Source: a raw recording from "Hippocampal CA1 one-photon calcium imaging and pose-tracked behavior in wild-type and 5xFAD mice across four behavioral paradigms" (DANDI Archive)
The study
A collection of 201 miniscope sessions from 47 freely moving mice in open fields (plain, with floor patterns or with objects) or a contextual fear task. It was made for asking how CA1 cells represent place, movement, objects and context across days, genotypes (wild type, 5xFAD Alzheimer's model) and treatments (saline, MK-801).

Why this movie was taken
It is one plain open-field session, day 1 of 3, of wild-type female F48 (13 months; saline group, but no injection that day) in a round 98 cm arena. Dorsal CA1 is imaged through a GRIN lens; GCaMP6s brightens as calcium rises in active neurons. Left: fluorescence, fixed contrast. Right: local dF/F above each pixel's 30th percentile, diffuse background removed, black 0 to white +19.7%; field-wide changes show only on the left. The 59.43 s clip starts 254 s into the session; 178 frames, each averaging 10 (about 0.33 s), so fast events are blurred. Pixels 2.45 µm. Motion-corrected by the authors; lossy compression leaves blocky texture. Scored behaviour: by the wall throughout; 2-s mean speed 0-2 cm/s, non-zero only at 22-24, 30-42 and 44-46 s. The clip was not chosen for its content.

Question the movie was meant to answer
Which CA1 cells change in calcium, when and where, and does this relate to the mouse's movement?

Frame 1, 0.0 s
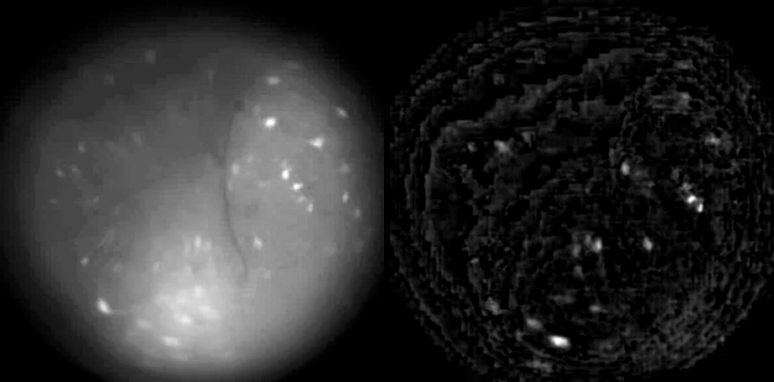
Dorsal CA1 neurons, mostly pyramidal cells packed in a thin sheet, are being viewed through a GRIN lens in a freely moving mouse. The CAG promoter drives expression in many cell types, so some may be interneurons. Spike bursts open voltage-gated calcium channels, and GCaMP6s reports the calcium entering the soma, rising over a fraction of a second. Its half-decay after viral expression averaged about 0.5 s in visual cortex and 1.8 s in motor cortex (PMC4177405). Each bright spot is probably one soma, while the haze combines out-of-focus cells and neuropil. The dark curved line is a blood vessel, whose haemoglobin absorbs light. In other work, many CA1 cells fire at particular places during running, whereas immobility favours brief synchronous bursts during sharp-wave ripples. This recording asks which cells change calcium, and whether that follows movement.

Here the mouse is by the wall with a scored speed of zero, yet CA1 is not silent: a sparse, scattered set of cells is above its own baseline. These include a soma at the edge of the hazy bright patch, a small group above that patch, cells next to the vessel, and two dimmer members of a short chain beyond it. The chain's two brightest somata are only about 4-8% above baseline, so most of their brightness probably reflects high resting fluorescence, from strong expression or good focus, rather than current firing. One frame cannot separate new transients from decaying ones.

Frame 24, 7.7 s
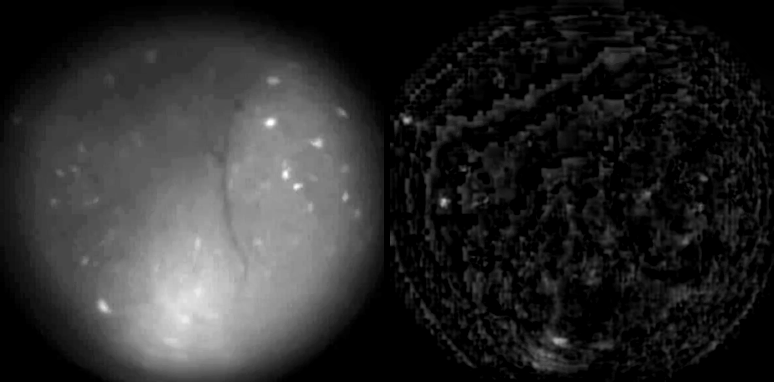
CA1 activity passes from one small group of cells to another while the mouse's scored speed stays at zero, so locomotion is not needed for it. The starting cells part company: one dim chain member and the soma beside the lower vessel lose most of their dF/F within about 1.3 s, so they were probably past their peaks. The cells above the hazy patch dip, recover at 2.0 s and are nearly gone by 3.4 s, with one flickering back at 4.0 s. The soma beyond the upper vessel and the other dim chain member decline over several seconds, so they either kept spiking or clear calcium slowly.

Several somata at the patch's outer edge are bright together by 1.3-2.0 s and fade unevenly. One dims to 2.7 s, jumps again at 3.0 s and is still moderately bright now, which suggests a second burst followed by clearance. At 5.0 s, neighbours beside the upper vessel switch on and fade over about 2 s; ripple-associated firing is possible but untested here. On the opposite flank, one soma has climbed gradually since about 5.4 s and another at the far margin appears at 7.4 s.

The haze brightens across the field, most sharply at 6.4 s, blurring the patch somata. This could be shared neuropil calcium, but a focus shift is equally plausible.

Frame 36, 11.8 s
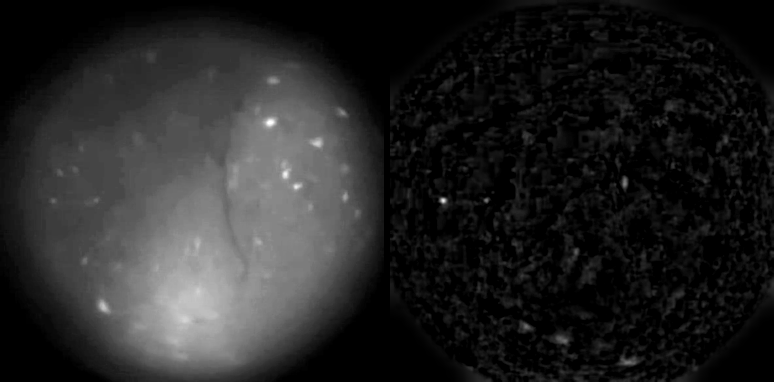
CA1 keeps handing activity between small sets of cells while scored speed stays at zero. Between 8.1 and 8.7 s, somata at the lower vessel and neighbours beside the upper vessel rise within about two frames of each other, then fade unevenly over 1-2 s. A second set jumps within one frame at 10.1 s: a soma against the vessel, its neighbour just beyond, and a cell on the opposite flank. The vessel soma dominates to 11.1 s and is now fading. Separate sets firing about 1.5 s apart argue against one population-wide burst, although near-simultaneous rises within each set leave room for brief synchrony that 0.33 s averaging would hide. Their order alone does not show a replay sequence.

The flank soma active at 7.7 s stays bright for the full 4 s, while its companion at the far margin fades. Repeated bursts probably sustain it, since calcium from one burst should have declined more. Somata at the patch's outer edge are also active, and another has just joined them.

The haze remains high, with a dip near 9 s, through about 10.4 s, then falls across much of the field, not just the patch. Shared neuropil calcium or a reversible focus shift could explain this.

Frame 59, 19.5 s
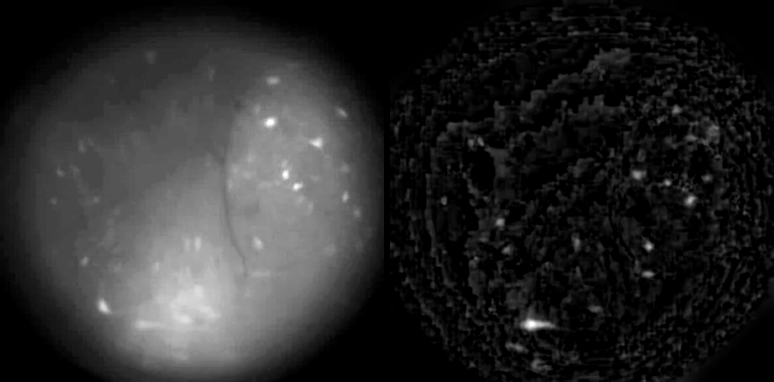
CA1 recruits cells one small group at a time, then more broadly, still at zero scored speed. A soma beside the vessel and one inside the hazy patch rise together, the first peaking near 13.1 s; one frame later, at 13.4 s, a soma at the patch's inner edge switches on strongly. All three have faded markedly by 14.4 s. Two neighbouring patch cells follow at about 15.4 s. The flank soma weakens slowly from about 11.8 s, suggesting that its sustained firing has slowed and calcium clearance dominates.

Recruitment is then staggered over about 0.7 s: a cell near the brightest resting soma fires at 15.8 s, and a cell at the patch's outer edge, one on the opposite flank and one beyond the lower vessel join by 16.5 s. The edge cell's tapered tail may be a proximal dendrite, an overlapping neighbour or lens distortion. It dims to 18.8 s and recovers now, consistent with a second burst, although the haze dips and recovers too, so focus may contribute.

Several cells scattered beyond the vessel are now active together, which were quiet at 18.1 s. Ripple-associated recruitment is possible, but CA1 cells also synchronise outside ripples (PMC12517686), and refocusing could add to it.

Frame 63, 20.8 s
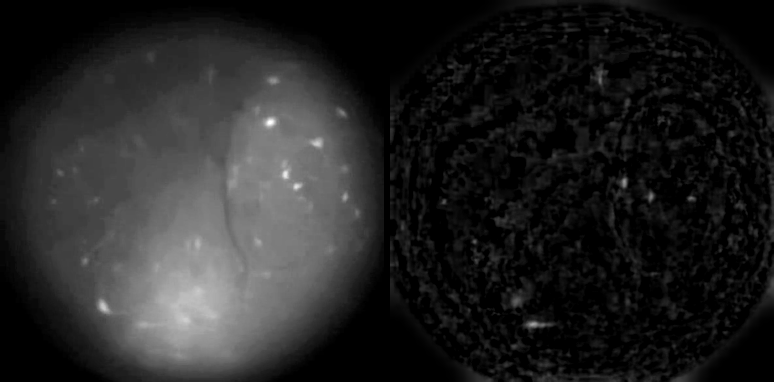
CA1 passes activity to new cells as the scattered group fades, still at zero scored speed. The two somata by the lower vessel lose most of their dF/F by 20.1 s. Meanwhile two cells beside and just beyond the upper vessel emerge at 19.8 s, are strong at 20.1-20.5 s and are now fading. Because neighbours move in opposite directions, a field-wide focus change alone cannot explain these rises; the pair probably fired nearly together.

The patch-edge cell declines steadily, as expected if calcium is being cleared after its second burst. Near it, a broad, oblique glow appears at 19.8 s and weakens, perhaps an out-of-focus soma with dendrites or local neuropil.

Several unrelated cells now dim together, losing about a third of their signal within 0.3 s, while the haze drops. That equals a half-decay near 0.6 s, which is within the range reported for GCaMP6s (PMC4177405), so calcium clearance alone could explain it; lower background may add a little. CA1 is left with only a few weakly active cells.

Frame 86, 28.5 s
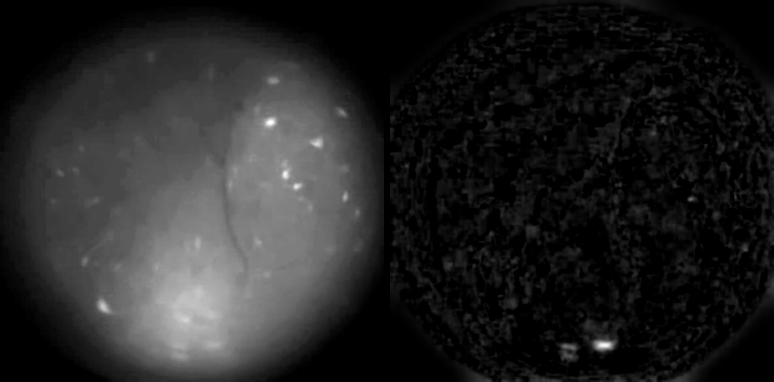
CA1 briefly recruits a wider set of cells, then falls nearly quiet except for neighbours at the patch's far margin. A soma beyond the vessel, fading from its earlier transient, switches on again abruptly at 22.2 s. By 23.5 s it is joined by a bright cell at the patch's inner edge, two somata between that cell and the vessel, and weaker cells within the patch and near the brightest resting soma. Two marginal patch cells enter last, at 23.5-23.8 s.

This recruitment falls in the first bin of non-zero speed (22-24 s), so a small movement or arousal change may have driven it; in other work, arousal changes at rest increase the firing of some CA1 place cells (PMC13400744). One coincidence is weak evidence, especially as scattered recruitment at 19.5 s occurred without scored movement. The haze also rises, then falls as most of these cells dim by 24.8 s, so added background may contribute to the calcium changes.

The brighter marginal cell outlasts the others, halving over about 3 s, consistent with slow calcium clearance, perhaps prolonged by further spikes. Its neighbour now fires strongly at zero speed, showing that CA1 remains selectively active during immobility.

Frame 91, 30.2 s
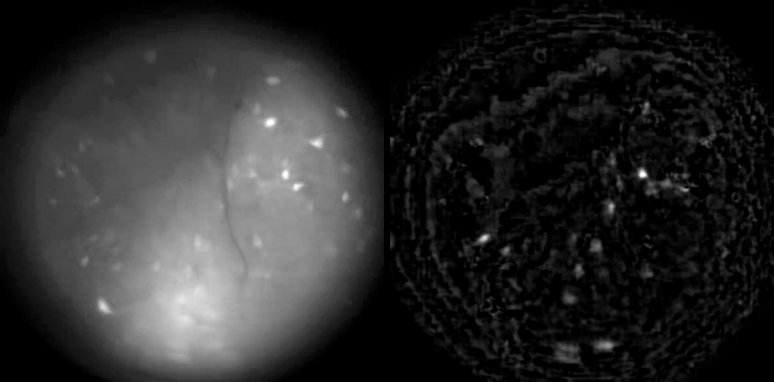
CA1 shifts from near silence to broad, scattered recruitment, in two steps. While scored speed is still zero, a weak, diffuse pair between the vessel and the bright chain brightens at 29.5 s and starts to fade by 29.9 s. Then, within about one frame, several separate cells rise together: a soma just above that pair, one against the patch side of the vessel, several inside the patch, and a soma on the opposite flank that was only faint at 29.9 s. The marginal cell loses calcium steadily while its neighbour regains signal, so they are not simply following a common signal.

The jump falls at the start of the 30-42 s movement period. Arousal or movement-related input may recruit these cells, but the 2-s speed average cannot show which came first, and a ripple-like burst just before movement is also possible. The haze rises at the same time, so shared neuropil calcium or a focus shift may contribute. The selective somatic rises nevertheless suggest real firing.

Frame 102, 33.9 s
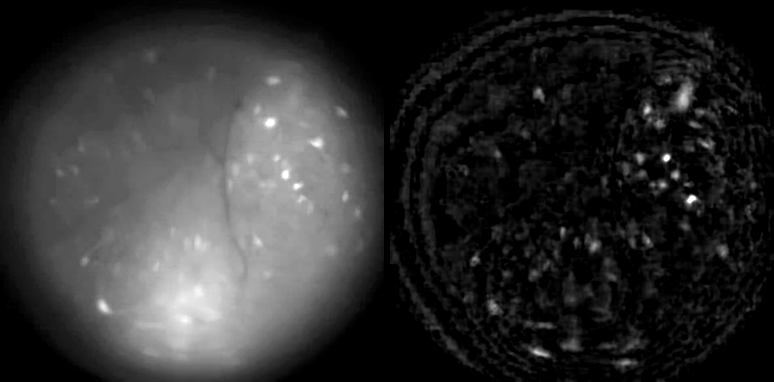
CA1 turns the initial recruitment into a longer-lasting, selective pattern as scored movement continues. By 30.9 s, several somata around the bright chain beyond the vessel are active, with neighbours at the patch's outer margin and one cell high on the opposite flank. Two of the chain-side cells stay strong for the full 3 s, so repeated spiking probably sustains them, while the soma that led this group at 30.2 s holds to about 31.9 s and has mostly faded by 33.9 s.

A new soma at the patch's upper edge switches on sharply at 31.9 s and has lost more than half its signal by 33.9 s: a brief burst followed by calcium clearance. These different time courses fit cell-specific firing better than one shared event. Movement-related or place input could drive it, but one slow episode cannot distinguish them.

One marginal soma fades, leaving a thin streak, perhaps a dendrite or overlapping cell. Many weak signals now appear among the chain and patch cells, and several somata that were already bright at rest gain signal slowly rather than in bursts. The haze is climbing too, so shared neuropil calcium or out-of-focus light may contribute to the weaker ones.

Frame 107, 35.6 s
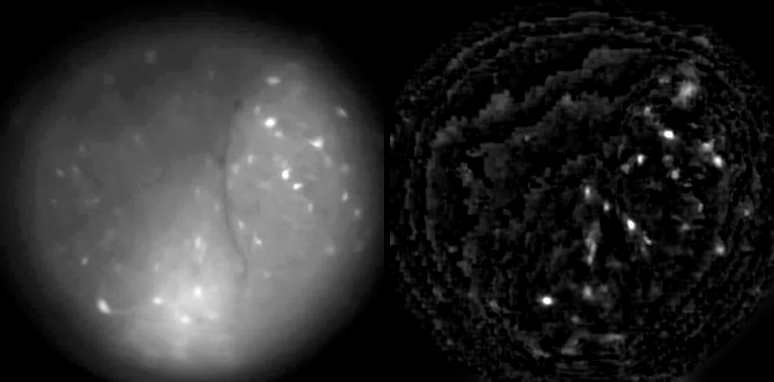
CA1 hands activity from the chain beyond the vessel to cells flanking it, then recruits new cells near the chain while scored movement continues. The two sustained chain-side cells fall to about half or less by 34.9 s and keep declining, so their spiking has probably slowed or stopped. A patch soma and one soma on each side of the lower vessel begin rising in the same frame, at 34.3 s, and all are strong by 34.6 s, so the three probably burst within a few hundred milliseconds. Two of them, the patch soma and the patch-side vessel soma, were also active together near 13 s. Shared input could explain this, but such coincidences cannot establish an ensemble.

Their time courses then diverge: the patch-side vessel soma has largely faded, while its partner across the vessel declines more slowly and the patch soma stays bright, probably through further spikes. Elongated glows beside the pair may be dendrites or out-of-focus neighbours.

By 35.3 s, a soma beside the brightest resting cell and another at the outer margin are active. The haze falls meanwhile, so a focus or background change may hasten some declines, but not explain these rises. The broad, terraced dF/F on the opposite flank is probably residual background.

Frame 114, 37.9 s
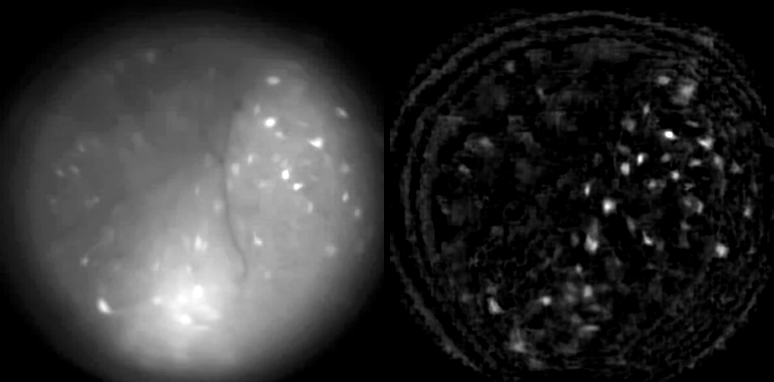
CA1 clears calcium from the trio that rose together, then re-engages one of them alongside new partners while scored movement continues. The patch soma and the soma across the lower vessel decline over about 2 s, as expected if spiking has slowed and calcium is being pumped out. Their patch-side vessel partner is undetectable by 37.6 s, then becomes strong within one frame at 37.9 s, probably in a second burst. The other two do not return with it, which weakens the idea that the three form a fixed ensemble.

A soma just beyond the upper vessel has been gaining signal in steps since 33.6 s and strengthens further at 37.9 s, when a tailed marginal soma beside the patch also jumps. Two somata nearer the chain stay bright throughout, so repeated spiking probably sustains them.

Many weaker chain-side and patch signals accumulate from 36.9 s as the haze rises, most sharply at 37.9 s. Fine detail loses contrast meanwhile, which points to added diffuse light rather than sharper focus. Such light, from neuropil or defocused cells, could inflate the small rises, though it hardly explains the abrupt vessel-soma transient beside declining cells.

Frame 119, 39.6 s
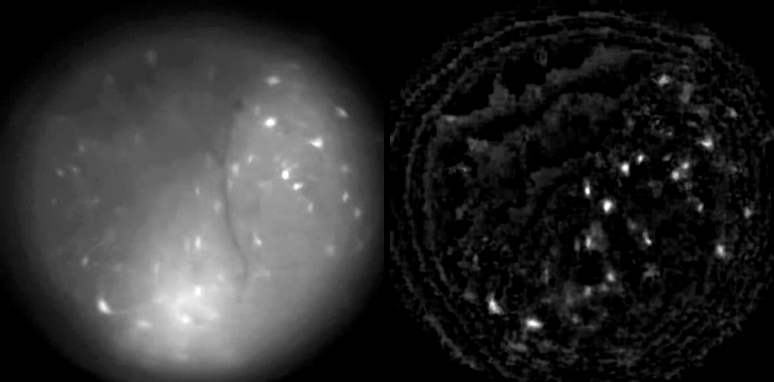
CA1 keeps a dozen or more cells strongly active while many weaker signals drop away, as scored movement continues. The patch-side vessel soma stays at its peak to about 38.6 s, dips at 39.3 s and partly recovers now. A small soma just above it does the same, falling to 38.6 s and strengthening to 39.6 s. Renewed spikes in both are likely, perhaps from shared input.

At the patch's outer margin, a compact soma switches on at 38.6 s, peaks near 38.9 s and is now declining slowly. It lies where the tapered cell fired at 16.8 s but shows no tail, so it may be an overlapping neighbour or the same cell at another focus. The tailed marginal soma nearby was already active and stays so, so these neighbours began firing at different times.

Many weak patch and chain-side signals fade after 38.3 s as the haze falls, so a focus or background change probably contributed to them. The new marginal transient and the recovering somata run against that fall, favouring cell-specific activity. Scored speed is non-zero throughout, so movement alone does not explain their staggered timing.

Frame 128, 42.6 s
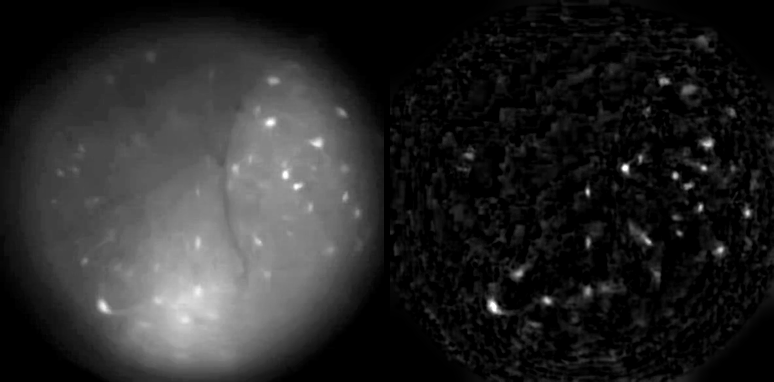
CA1 recruits another broad set of cells late in the movement period, its largest so far, then begins to run down as scored speed returns to zero. From 40.0 to 41.0 s, patch and chain-side cells strengthen along with the soma beyond the lower vessel; one beside the brightest resting soma and one against the upper vessel switch on sharply, while the patch-side vessel soma loses calcium. The haze rises and falls with this group, so a focus or background change probably adds to the weaker signals. Many begin weakening from about 41 s, before the scored stop at 42 s, but the active set thins gradually and many cells remain above baseline now. Stopping alone therefore does not explain the decline, although it may add to it.

Individual cells still follow their own courses. The untailed marginal soma stays bright to 41.0 s and has lost most of its signal by 42.3 s, while its tailed neighbour remains at its peak, probably through repeated spiking. A patch soma and one on the opposite flank peak near 41.6 s, against the falling haze, then fade. Another cell at the patch's outer edge strengthens through 42.3-42.6 s, showing that recruitment continues at zero speed.

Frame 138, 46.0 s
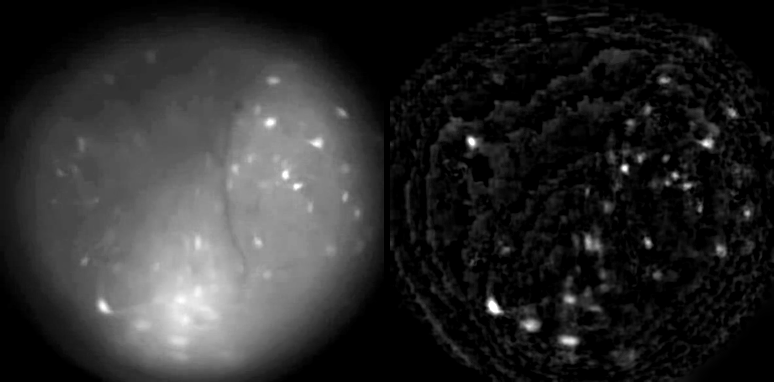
CA1 first lets activity run down, then recruits a new group as movement resumes. Through 44.3 s, the patch-edge soma that was strengthening at 42.6 s fades along with weaker patch cells, as expected if calcium is being cleared. The tailed marginal soma and one just beyond the upper vessel stay bright, and several somata that were bright at rest, mostly beyond the vessel, hold smaller rises. Continued spiking across the stop is possible, but so is a lasting focus change.

The recovery is staggered: a neighbour of that vessel soma rises by 45.0 s, a quiet soma on the opposite flank and several patch cells by 45.3 s, and two somata low in the patch become strong by 46.0 s, when the vessel-side neighbour has already faded. All this falls within the 44-46 s movement bin, so movement or arousal may help recruit them, but no recruitment is evident at 44.3 s.

The patch haze rises too and broad residual background appears, so shared neuropil calcium or a focus shift may inflate the diffuse patch signals. The compact flank soma is more convincing.

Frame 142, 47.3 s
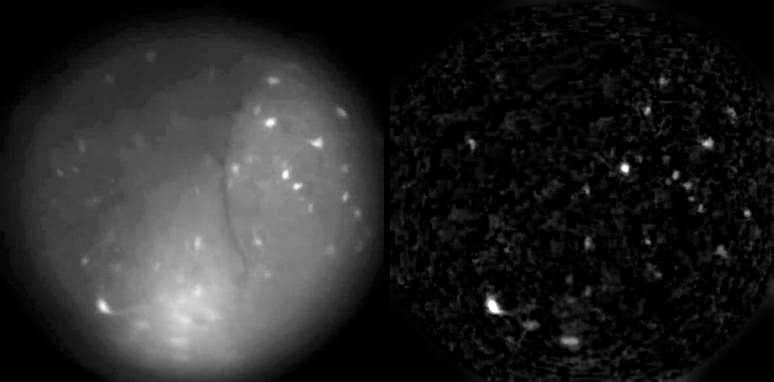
CA1 falls back to a few active cells once scored speed returns to zero. The flank soma, brightest near 46.0 s, dims progressively and is faint by 47.3 s, as expected if it fired a brief burst and is now clearing calcium. The two somata low in the patch fade over the same second. Loss of movement-related drive could explain this, but so could bursts that simply ended, and the falling haze probably hastens the decline.

Not every cell follows. The tailed marginal soma and the one just beyond the upper vessel stay strong while their surroundings darken, so continued spiking through the stop is likely. Chain-side cells strengthen briefly at 46.3-46.7 s before fading, so the rundown is not simultaneous.

The broad glow in the upper patch shrinks to one compact soma, suggesting that much of it was neuropil or defocused light. The marginal soma's tail remains a thin, continuous process toward the patch, which favours a dendrite over an overlapping neighbour, though one-photon blur leaves this unproven.

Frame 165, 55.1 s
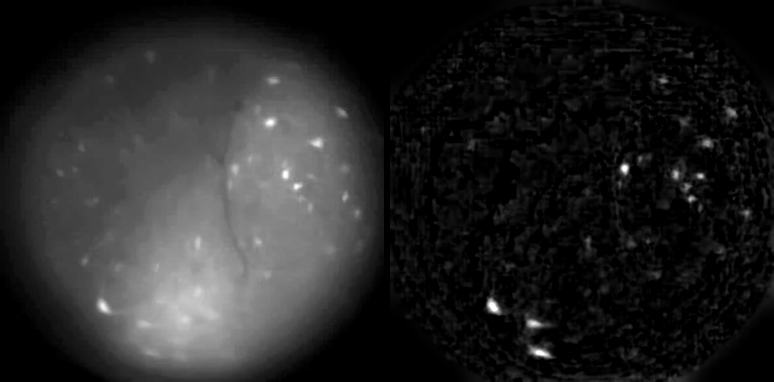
CA1 keeps recruiting small groups while scored speed stays at zero, and one patch-edge pair is active together twice. By 48.7 s, the tailed marginal soma and the soma just beyond the upper vessel are the only strongly active cells, with weaker signal in a low patch soma, whose slow fade fits calcium clearance, and in somata that are bright at rest. At 50.0 s, a chain-side soma is bright. It weakens, then recovers fully by 54.1 s, probably by firing again. A quiet cell on the opposite flank also bursts briefly at 50.4 s.

At 51.0 s, a patch-edge soma beside the marginal cell is strong, with a faint partner below. Both weaken by 53.7 s; the soma returns from 54.4 s and the partner follows to peak at 55.1 s, much stronger than before. The pair also lit together in the first 2 s and at 31 s, but signal at the upper site appeared without the partner at 16.8, 38.9 and 46.3 s, so shared input is possible and a fixed pairing unlikely. The haze peaks slightly at 54.4 s, but the partner keeps rising as it falls, so brightening alone does not explain the return.

The two persistent somata stay raised about 9 s after the scored stop, so their signal does not require ongoing locomotion. Place-related input remains possible, since the mouse is nearly stationary.

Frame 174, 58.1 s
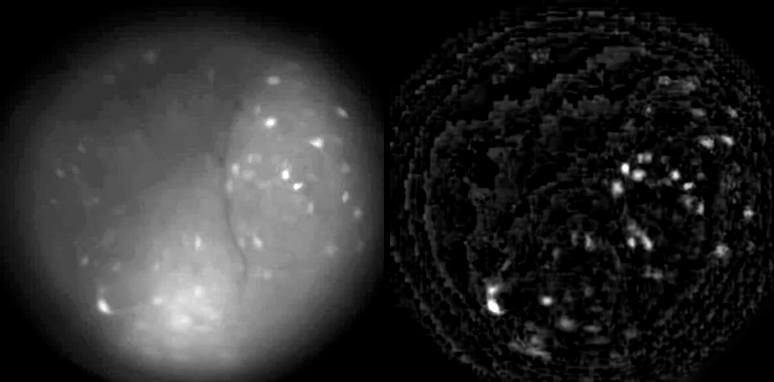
CA1 clears calcium from the patch-edge pair, then recruits a broad set of cells while scored speed stays at zero. The pair dims together from 55.4 s and is down to diffuse remnants by 57.1 s, as expected after a shared burst. A soma against the far side of the lower vessel fires by 56.4 s, and the recurring chain-side soma rises again at 56.8 s. By 57.8 s the first soma's neighbour has joined, as have somata flanking the upper vessel and several chain-side and outer-margin cells; a patch soma, weakly active at 56.8 s, becomes strong only at 58.1 s.

As at 19.5 s, such wide recruitment does not need scored movement. Population bursts, as in ripples, could contribute, but the haze rises and broad residual background appears, so neuropil calcium or a focus shift may inflate the weaker signals.

The two persistent somata stay bright 12 s after the scored stop, and several somata bright at rest beyond the vessel also remain above baseline. Sustained spiking fits, but a lasting focus shift could contribute to the shared persistence. Above the marginal soma, a second compact signal appears at 58.1 s, perhaps a neighbouring soma or another dendrite.

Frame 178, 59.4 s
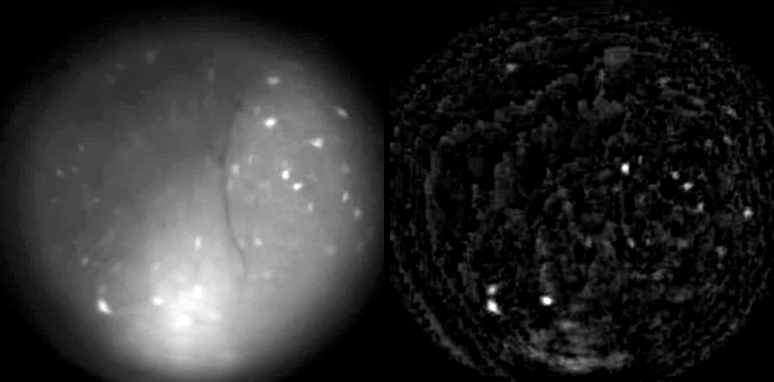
CA1 lets the broad recruitment run down while a few cells keep firing, still at zero scored speed. Most somata flanking the vessel and on the chain side weaken from 58.4 s and are faint or gone by 59.4 s, as expected if a brief burst ended and calcium is being cleared. The low patch soma follows its own course: it strengthens to about 58.4-58.8 s and is still bright, so its spiking probably began later or lasted longer.

The patch haze keeps rising as the recruited cells fade, so the haze does not simply track their firing. Shared neuropil calcium or a focus change could explain it, and the brighter background may hasten some apparent declines.

The marginal soma and the one beyond the upper vessel remain raised 13 s after the scored stop, along with several somata that are bright at rest. The signal above the marginal soma persists as a separate spot, which favours a neighbouring soma. Across this clip, activity is selective and staggered: new transients began about three times as often in the scored movement bins as outside them, yet whole groups also fired at zero scored speed.

